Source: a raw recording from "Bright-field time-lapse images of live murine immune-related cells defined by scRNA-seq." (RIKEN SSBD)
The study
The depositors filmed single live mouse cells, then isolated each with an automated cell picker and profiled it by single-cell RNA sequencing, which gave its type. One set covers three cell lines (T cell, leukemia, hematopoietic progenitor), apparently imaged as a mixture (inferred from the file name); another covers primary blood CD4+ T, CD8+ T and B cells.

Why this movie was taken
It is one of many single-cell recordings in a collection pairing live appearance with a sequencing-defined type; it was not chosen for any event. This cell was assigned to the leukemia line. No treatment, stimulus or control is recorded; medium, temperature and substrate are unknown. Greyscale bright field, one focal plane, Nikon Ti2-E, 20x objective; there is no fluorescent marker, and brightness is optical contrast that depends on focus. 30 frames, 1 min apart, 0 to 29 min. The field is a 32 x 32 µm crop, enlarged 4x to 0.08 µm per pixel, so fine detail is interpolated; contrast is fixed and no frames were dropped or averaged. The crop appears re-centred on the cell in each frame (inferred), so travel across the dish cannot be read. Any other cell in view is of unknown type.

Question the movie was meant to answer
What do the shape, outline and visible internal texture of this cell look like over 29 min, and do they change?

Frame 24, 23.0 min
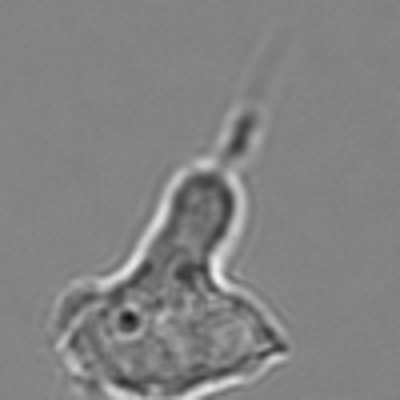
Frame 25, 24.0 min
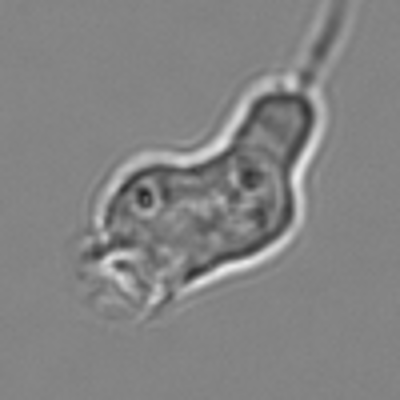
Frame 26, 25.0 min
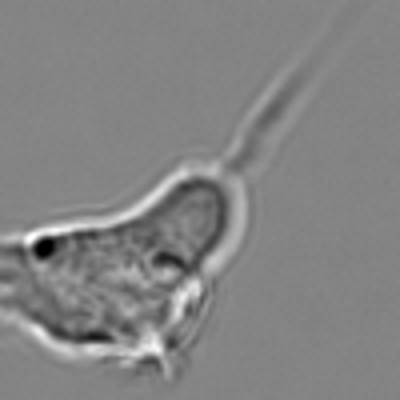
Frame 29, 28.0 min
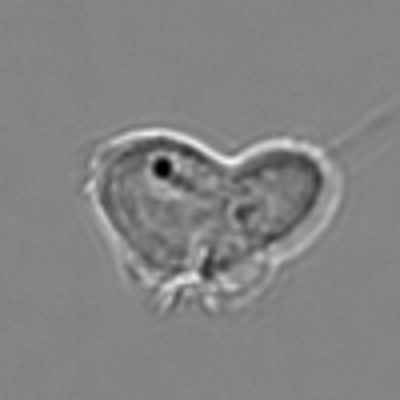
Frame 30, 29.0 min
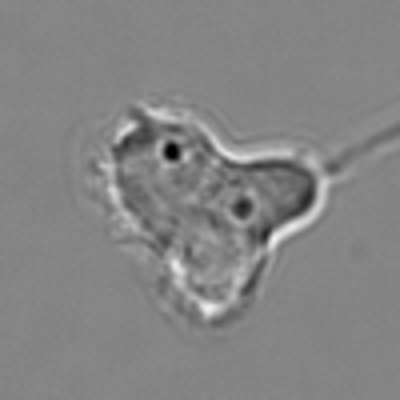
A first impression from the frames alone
Long-lived thread pivots about one anchor as the cell crawls away and turns. Seen: a thread leaves the finger tip at 20 min and remains to the end. It swings as the cell turns, yet its line keeps passing within about 2 µm of one dish position that the cell covered at 19 min, while the finger moves almost 40 µm away. Established: migrating cells commonly leave retraction fibres. Inference: this is an anchored fibre or membrane tether, drawn out or fed from the rear, rather than a filopodium. Its survival over about ten minutes, a stall and a turn raises the question of what supplies membrane to it. The anchor itself lies outside the crop late in the movie.

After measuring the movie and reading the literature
A crawling leukemia cell trails an anchored thread
In one mouse leukemia cell, a thin thread from the rear stretches from about 5 to nearly 40 micrometres as the cell crawls away and turns, and in all ten frames its line passes through one fixed point, as expected of a tail stuck to the dish; two of three other leukemia cells also had rear threads, but a single pivot could not be shown for them.

What could not be tested comes first. Bright field cannot show adhesion, tension, membrane or actin in this thread, and after about frame 26 its far end is outside the crop. A single pivot also failed to appear in either of the two other movies with threads, possibly because several threads were mixed. The claim therefore covers one thread on one cell.

Crawling leukocytes often leave retraction fibres behind a rear finger, the uropod (established). To ask whether this one is held in place, I registered the moving crops on their faint background; 160 frame pairs gave consistent positions, assuming an accurate stage.

In that frame, 10 of 10 thread lines (frames 21-30) meet at one point, with rms miss 0.21 um, and each line misses the point predicted by the other nine by less than 0.5 um. The thread swings from 60-69 to 30 degrees while its near end moves from 4.9 to 38 um from the pivot. The cell lay over that place at 19 min. A thread lying along the cell's recent path would be wrong by 10-64 degrees rms, against under 1 degree for the pivot, though the pivot was fitted to the same lines.

The precision should not be overstated. The lines were seeded by hand; jittering the seeds by 0.24-0.64 um raises the median rms to 0.24-0.73 um, with a poor tail up to 4 um, and angles changing smoothly with time give 0.72 um. About 1 um is a fair statement, still inside the first reader's 2 um.

Other details go against a simple single end. The thread can be traced about 3-6 um past the pivot, fading, and it is kinked in frame 27. A stuck length or defocus could explain the first. Fainter threads trailed on the other side in frames 11-18, so the late thread is not the cell's first. Some of these point near the same place, and the body jumped back 19 um between 17 and 18 min... that is, from frame 18 to 19. Reuse of one anchor is conceivable, but rear threads often point that way by chance (0.05-0.44 per frame) and the cell passed beyond the pivot.

Rear threads were seen in 2 of 3 other leukemia movies and in neither of two round cells, one progenitor and one T cell. Too few were opened to compare cell types.

No projection or averaging was used; cropping moves the frame and hides the far end, which registration only partly repairs.

The record says nothing of threads. The nearest opened work, on neutrophil tethers with substrate anchor points under flow, already describes the kind. What is left is a clean example without flow: ordinary, but well measured.

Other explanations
Free-trailing thread, or one lying along the path: about 4%. Contradicted by the lag test (10-64 deg error) and the shuffle; a smooth angle trend gives 0.72 um, so concurrence alone is less decisive than the shuffle suggests.

Filopodium or cytoneme grown outward: about 4%. The fixed pivot on ground just covered argues against it; composition unknown.

Foreign fibre caught on the cell: about 5%. Two other leukemia movies have rear threads and this cell had earlier ones; not excluded.

Artefact: about 2%. Each movie is a moving, re-centred 32 um crop enlarged 4x, with no projection and no frames averaged or dropped (record). Interpolation cannot draw a long thread of 4-8 or more grey levels on a background sd of 1.1-1.3. Cropping could fake apparent motion, so coordinates were registered; that improves convergence from 1.6 to 0.21 um. Cropping does hide the far end. Defocus could produce the fading beyond the pivot.

An object outside the crop as attachment: not excluded in late frames; none is seen at the pivot while it is in view.

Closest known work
Nearest opened: PMC8230032 (passages), review of neutrophil tethers. Same: thin leukocyte tethers (about 200 nm, up to about 20 um) to a substrate anchor point, with membrane drawn from a reservoir. Differs: pulled by flow during rolling. Left as new: only the measured pivot, nearly 40 um reach and at least 9 min life in one freely crawling leukemia cell.

PMC12887596 (passages opened), Dictyostelium. Same: amoeboid cells leave retraction fibres, some with stationary vesicles, during random migration. Differs: organism, marker; no pivot geometry in the passages read.

PMC3656870 (passages opened), THP-1 monocyte tethers held by alpha4beta1/VCAM-1. Same: anchored tethers on a leukemic leukocyte. Differs: pulled by AFM, far faster.

PMC9630475 (passages opened), neutrophils with a uropod retraction defect. Same: rear fails to release. Differs: infected, elongated bodies, spikes likened to retraction fibres.

PMC9786993 (abstract only): long thin retraction fibres in the wake of migrating cells.

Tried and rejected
Automatic line search often picked halo or other features instead of the thread, so fits were seeded by eye and refined; the seed test shows real sensitivity.

Other movies, same fit: plate14_53 lines do not meet (rms 3.6 um, shuffle p 0.41; frames 19-30 rms 2.7, p 0.40). Plate6_56 rms 1.8 um, p 0.085, with the point at the visible near end, so uninformative. Several threads may be mixed there, so anchoring is neither shown nor excluded.

Elastic recoil as cause of the 18-19 jump: not adopted.

My first draft said the thread starts at about 2 um; the first traced distance outside the cell is 4.9 um (frame 22), and this is corrected.

